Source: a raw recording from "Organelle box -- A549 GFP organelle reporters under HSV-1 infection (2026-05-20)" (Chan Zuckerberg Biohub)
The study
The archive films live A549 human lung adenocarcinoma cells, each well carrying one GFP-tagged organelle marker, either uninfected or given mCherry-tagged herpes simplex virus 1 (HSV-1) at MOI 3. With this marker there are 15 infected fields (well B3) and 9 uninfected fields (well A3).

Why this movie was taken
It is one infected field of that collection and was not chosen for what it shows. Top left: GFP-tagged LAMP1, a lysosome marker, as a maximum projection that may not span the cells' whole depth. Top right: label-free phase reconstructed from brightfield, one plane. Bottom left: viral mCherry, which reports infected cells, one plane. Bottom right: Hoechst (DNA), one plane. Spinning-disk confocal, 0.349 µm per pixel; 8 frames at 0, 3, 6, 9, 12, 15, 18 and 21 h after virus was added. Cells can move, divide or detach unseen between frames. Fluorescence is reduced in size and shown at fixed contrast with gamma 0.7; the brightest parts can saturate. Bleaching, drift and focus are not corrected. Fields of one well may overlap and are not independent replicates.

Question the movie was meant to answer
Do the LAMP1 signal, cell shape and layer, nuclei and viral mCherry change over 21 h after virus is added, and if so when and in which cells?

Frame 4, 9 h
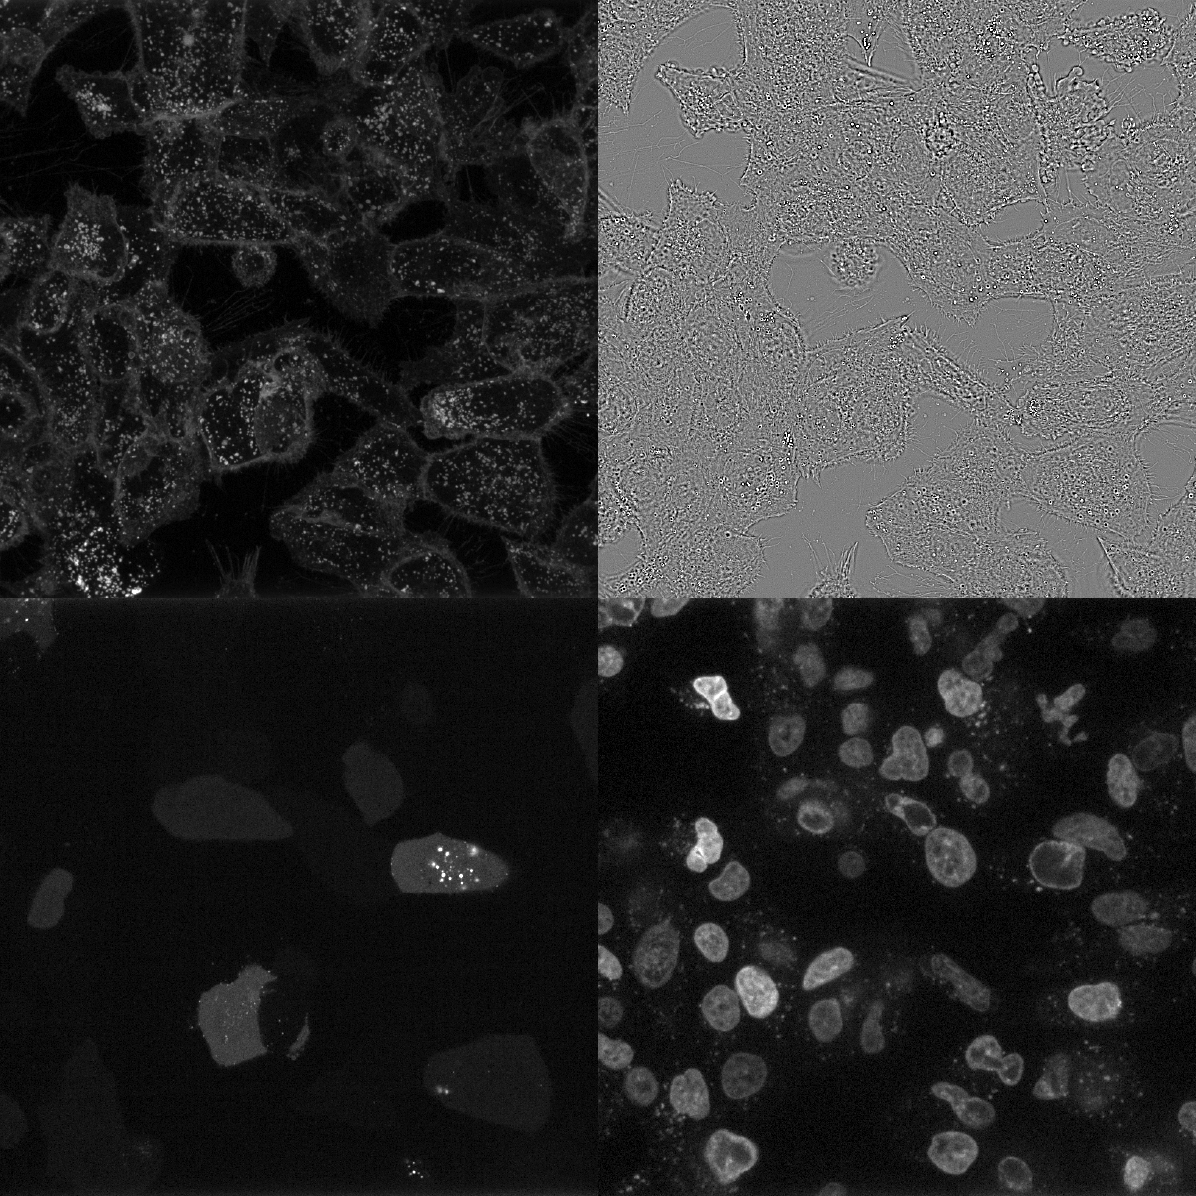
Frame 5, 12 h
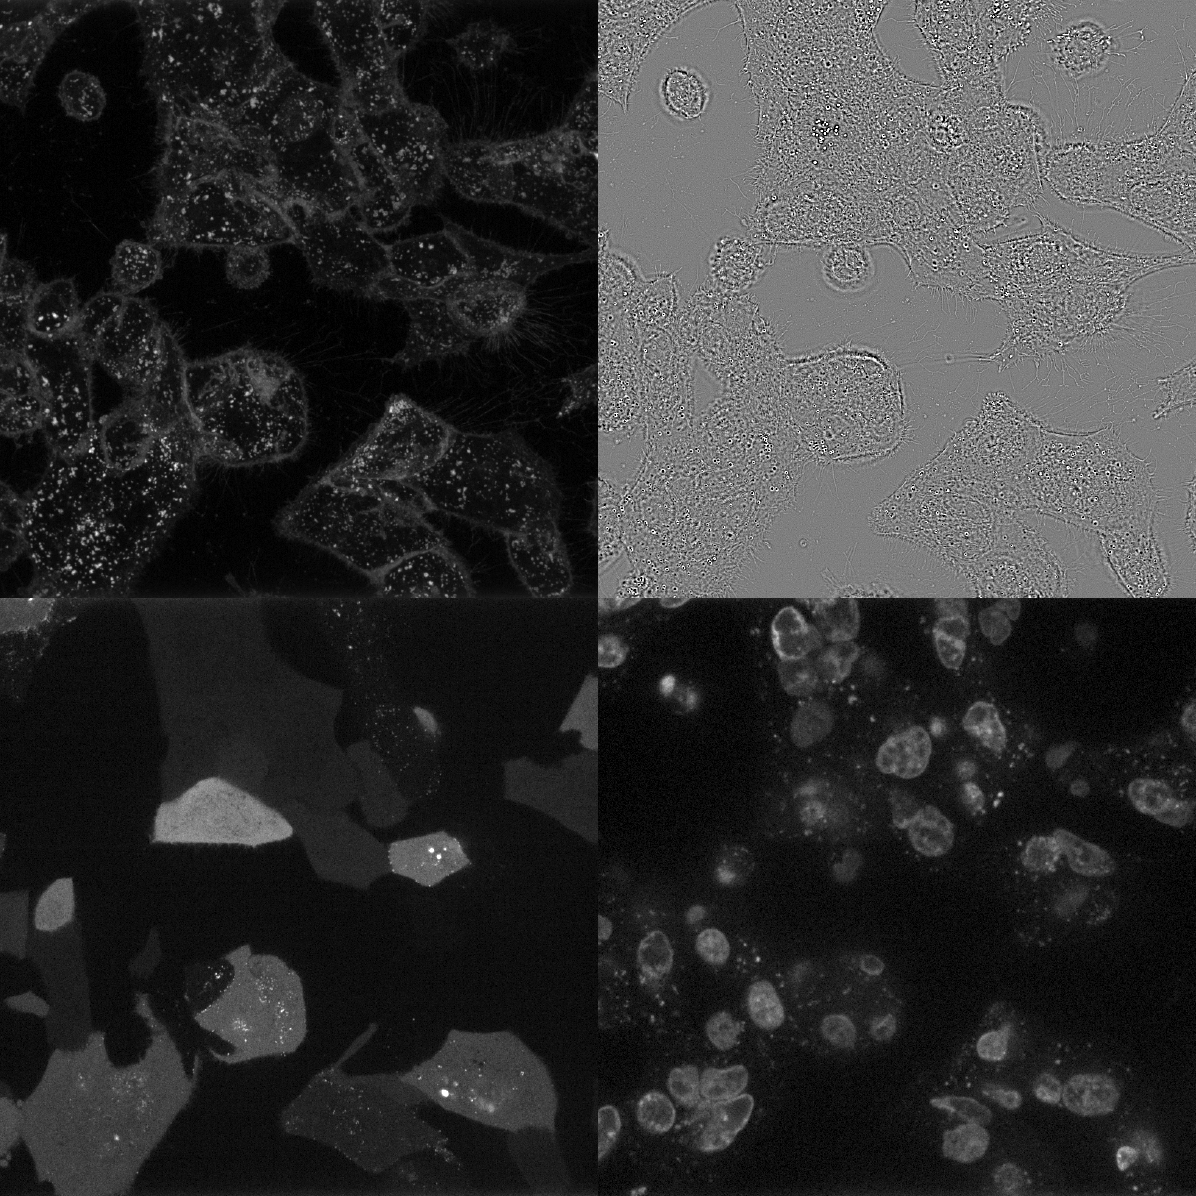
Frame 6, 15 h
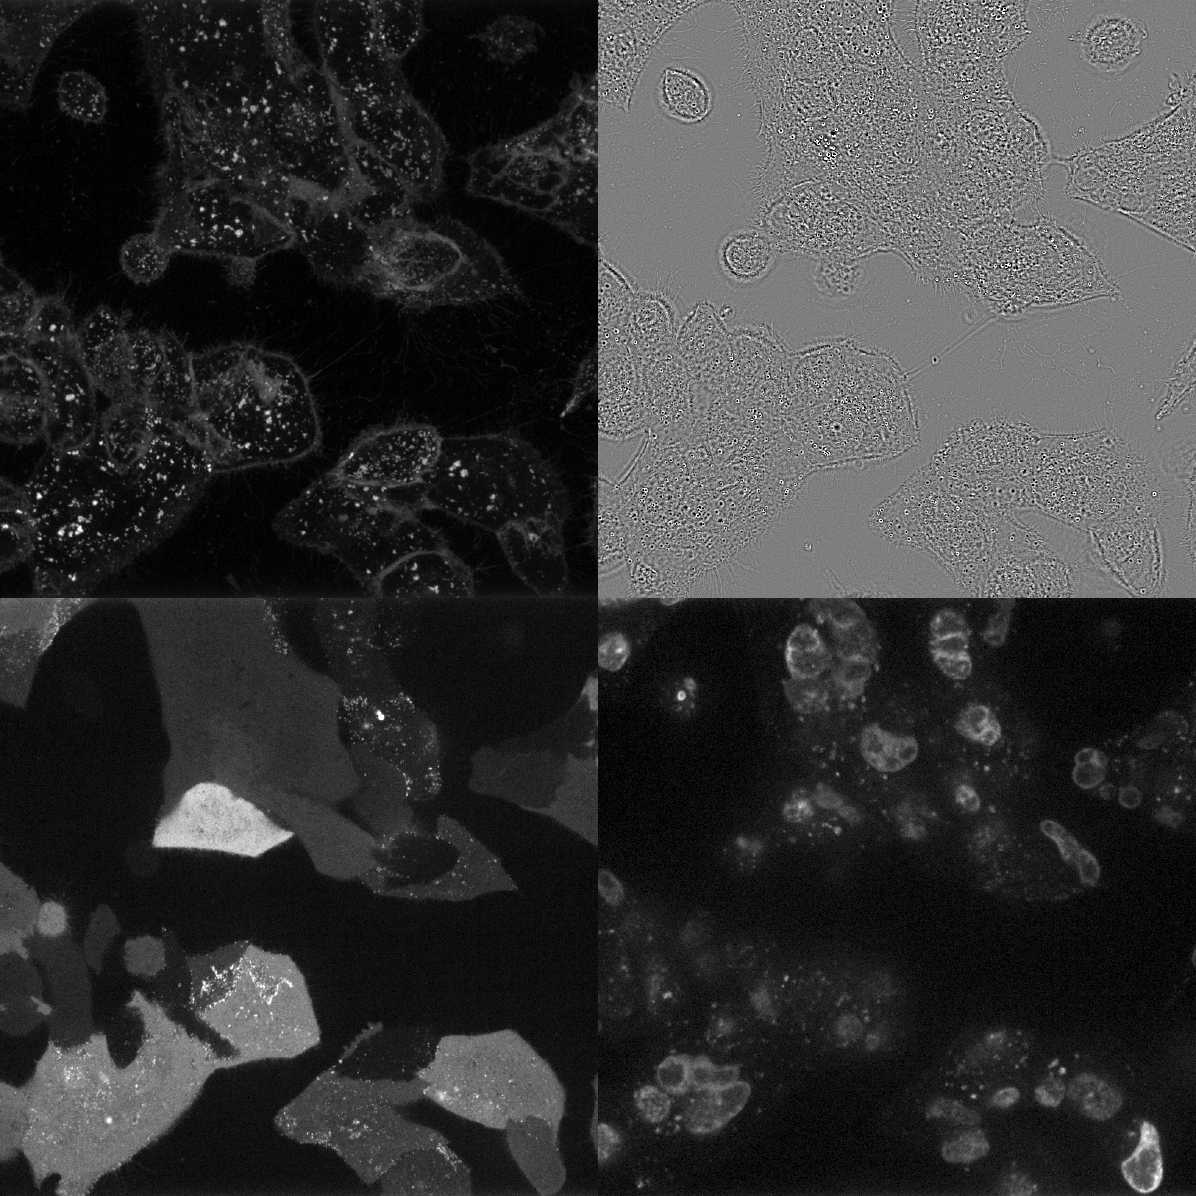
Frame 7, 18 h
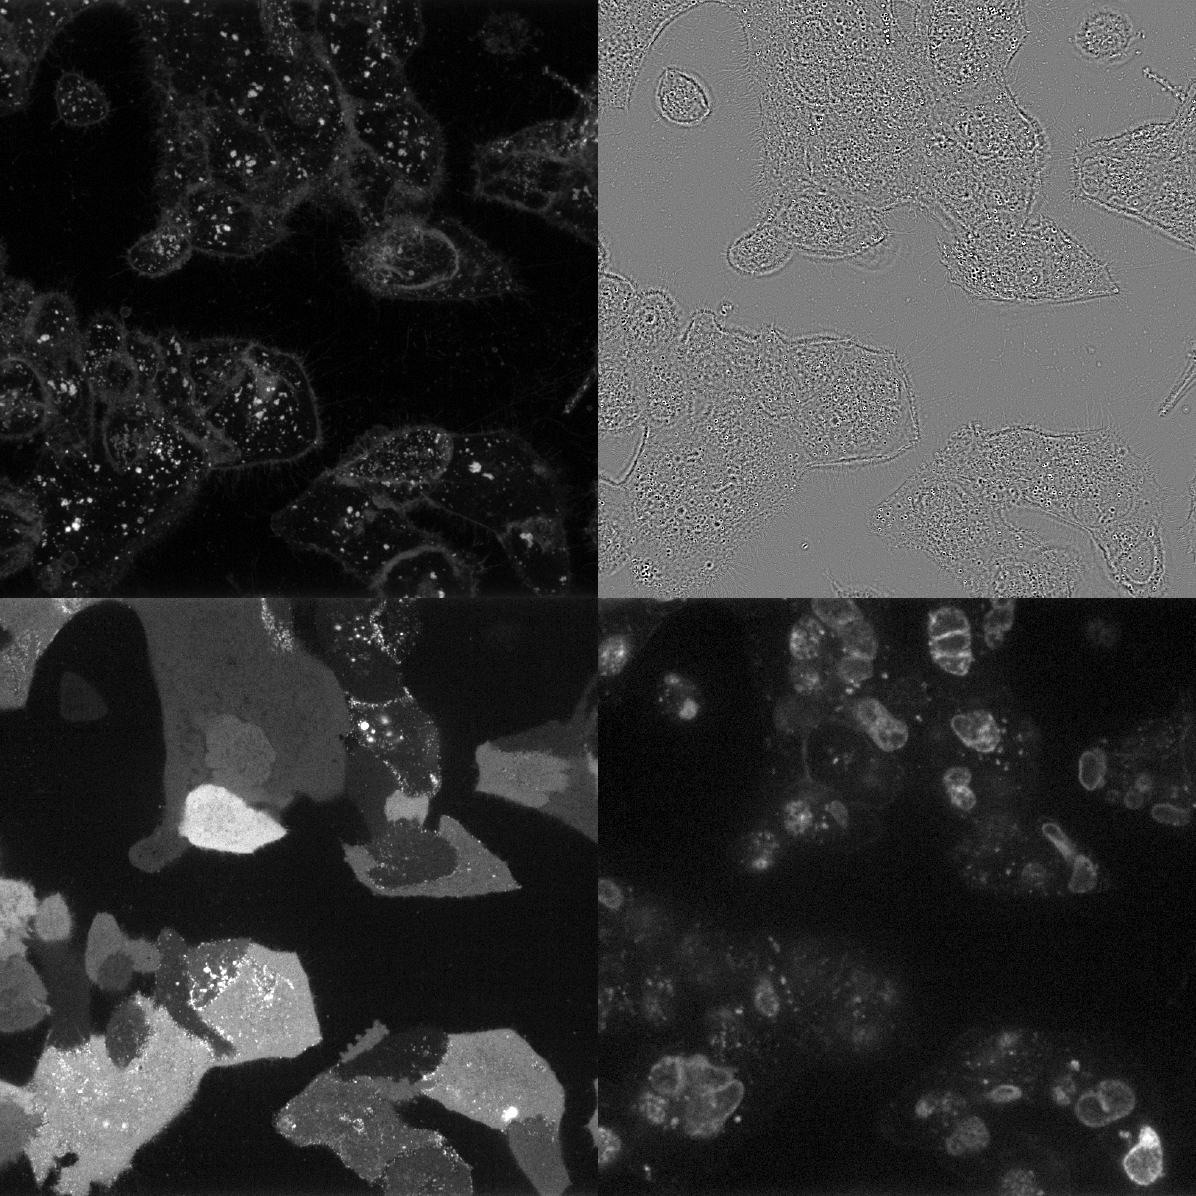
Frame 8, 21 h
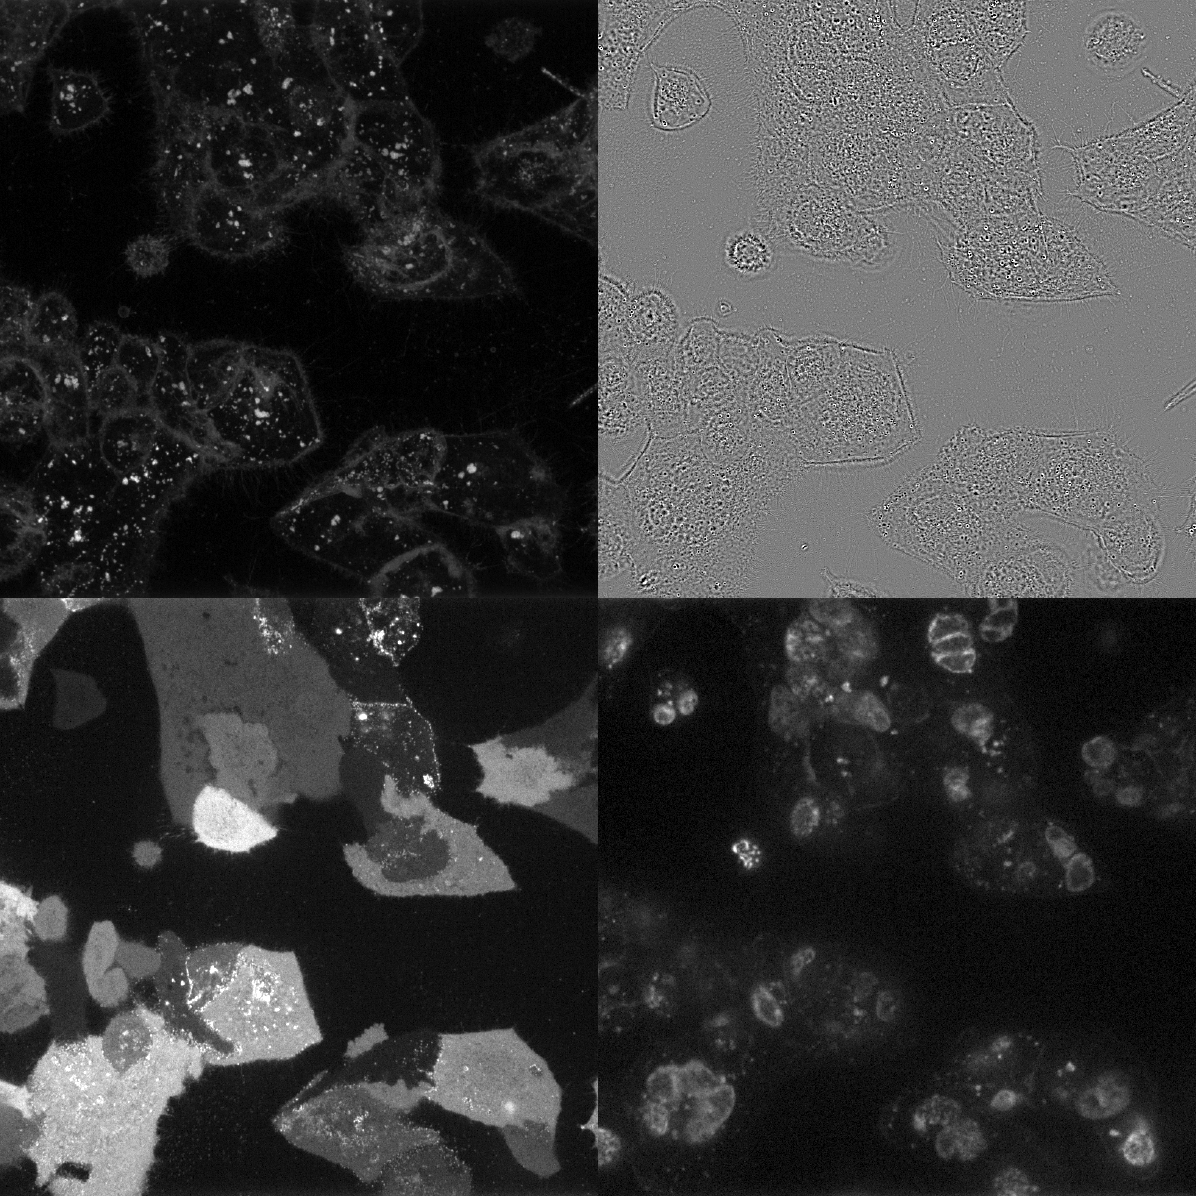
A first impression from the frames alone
Two kinds of mCherry distribution: bright and smooth without foci, or dim with nuclear foci and margin puncta. The frames show that the brightest cell stays almost uniform from 12 to 21 h, with no nuclear foci or margin puncta. Nearby cells with little diffuse mCherry gain large foci over their nuclei and rows of puncta at their edges. The early spindle-shaped cell had both strong diffuse signal and foci at 9 h, and the lower-central cell has diffuse signal plus puncta, so this is not one simple ladder of reporter amount. Inference: bright smooth cells may make the tagged protein but fail to assemble or export particles, or punctate cells may package nearly all of it. Other possibilities are a mixed virus stock with differently placed or cleaved mCherry, or puncta taken up from neighbours.

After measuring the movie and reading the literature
Some infected cells glow smoothly, others show dots
In cells infected with a red-tagged herpesvirus, how brightly a cell glows did not predict whether it showed red dots: 12 of 17 bright cell regions had none at 12 h and 4 had several, but two clean kinds of cell were not found and the cause cannot be told from these movies.

What cannot be tested comes first: the mCherry fusion is unidentified, there is no assembly marker and mCherry is one plane. Cause is therefore open.

HSV-1 builds capsids in the nucleus and releases particles at the cell edge, so a fluorescent structural protein usually gives nuclear foci and edge dots (established; PMC10883806). The first reader saw a very bright cell without these beside dim cells full of them and proposed two kinds.

The bright cell rises from 45 to 826 units between 9 and 21 h with no interior spot above threshold in 5 of 5 frames. Pasting real dots into it shows what that means. Most dots are found at 9 h and roughly half or more, with one donor lower, at 12 h; only large foci survive at 15 h; none at 18 or 21 h. A few edge bumps appear, most at 21 h. Its smoothness is thus shown at 9-12 h and unknowable late.

The two dim neighbours have many dots and edge rows, without LAMP1 excess. Nuclear position is clear in the spindle cell at 9 h and the top cell at 15 h, but at chance in the dim upper cell.

Two kinds is not supported as stated. At 12 h, 12 of 17 bright regions had no dots and 4 had at least three; among dim regions 12 of 15 had none and 1 had three or more. Brightness did not predict dot density at any of four times, apart from one weak positive result in a subset at 15 h. Density among spotted regions forms one peak. The many spotless regions at 21 h, 64 of 116, are weak evidence, since only 14 were large and quiet enough to be informative.

Against a simple continuum, state persisted in 13 of 15 tracked regions (p 0.007). Two changed from few to several spots; in the bright one these were mostly cytoplasmic and of uncertain nature. Punctate regions grouped at 21 h (p 0.0085) but not at 15 h (p 0.80).

I favour one virus with spread and concentrated pools varying between cells (about 40%, inferred), with a mixed stock close behind (about 30%). Failed assembly is possible but has no direct evidence, and nuclear foci can be capsid-free aggregates (PMC3432071). Single-plane imaging could have hidden dots at other depths. Cell-to-cell variation in HSV-1 reporter and output is known (PMC12153267); what is added is only that diffuse signal did not predict dots in one well. One uninfected field showed no such signal.

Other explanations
(a) Mixed genomes, one making free mCherry, another a structurally fused or cleaved one (about 30%). For: persistence in 13 of 15 tracked regions (p 0.007); like-like neighbours 0.76 against 0.68 expected at 21 h (p 0.0085). Against: no grouping at 15 h (0.55 against 0.58, p 0.80); split cells inflate grouping; one density peak; cells with both patterns need co-infection. Stock sequence is unavailable.
(b) Smooth cells make the protein but fail to assemble or export particles (about 10%). Fits 1 bright cell at 9-12 h and perhaps others; no assembly marker; export at 18-21 h cannot be judged in that cell.
(c) Uptake from neighbours or lysosomal remains (about 10%, partial). For: dots of the lower-right cell lie on LAMP1 more than shifted nulls (0.38 against 0.10), and other3's punctate region slightly (0.28, null 95th 0.24). Against: no excess in most other boxes, and nuclear foci are not uptake. LAMP1 is a projection and mCherry one plane, so depth is unmatched.
(d) Imaging limits (about 10%). Single-plane mCherry can miss dots at another depth, and noise and the display ceiling hide them in the brightest cell at 18-21 h. In other bright regions isolated dots of typical size are usually recovered (amplitude 146: at least half found in 12 of 12 at 12 h and 33 of 46 at 21 h; faint dots, amplitude 86: 8 of 12 and 17 of 46), so noise alone does not explain them; focal depth remains open.
(e) Green bleed-through: rejected. Mean mCherry at LAMP1 peaks in uninfected cells 0.5-1.3 against dot medians 86-314.

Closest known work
Nearest opened: PMC10883806 (passages): HSV-1 with gM-pHluorin and mRFP-VP26; nuclear capsid signal and particles gathering at cell edges and contacts. Same: dot locations. Differs: tags known; no bright smooth class in the passages read.
PMC12153267 (opened, passages): sorting by late-protein reporter; progeny appears above a threshold. Same: reporter amount against output between cells. Differs: output rises with reporter, whereas dots here do not follow diffuse signal; dots are not titres.
PMC3432071 (opened, passages): VP26 tags can make nuclear aggregates, often without capsids.
PMC5977239 (opened, passages): VP26-mNeonGreen HSV-2 with puncta, nuclear and membrane signal, and occasionally whole rounded cells without distinct fluorescence.
PMC7948757 (opened, passages): cells at different stages coexist at MOI 3.
Not opened, openings only: PMC3116869 (nuclear mRFP-VP26 virus and cell-filling dTomato virus used together in pseudorabies), PMC5977213 (mixed fluorescent HSV-1).
Left as new: only that, with an unidentified mCherry virus in one A549 well, diffuse level does not predict dots.

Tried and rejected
The first per-cell noise estimate gave impossible values (0 or infinite sigma in 74 of 397 regions); the a check table was discarded and replaced. A check failed on indexing and was rerun as a check. Two clean classes by mixture fit: not supported. The reader's pairing 'dim means punctate': not supported, 1 of 15 dim regions had >=3 spots at 12 h and 6 of 23 at 21 h. Bleed-through rejected. General lysosomal identity of dots not supported. Neighbour grouping was inconsistent between 15 and 21 h. Excess of zeros as evidence for a class: mostly uninformative after checking region size and noise. Interior counts leave out a 5-pixel margin, so edge dots are not in the region statistics; tracking by centroid kept 15 regions only. Pasted-dot counts can exceed the donor's own count because the donor's threshold differs.

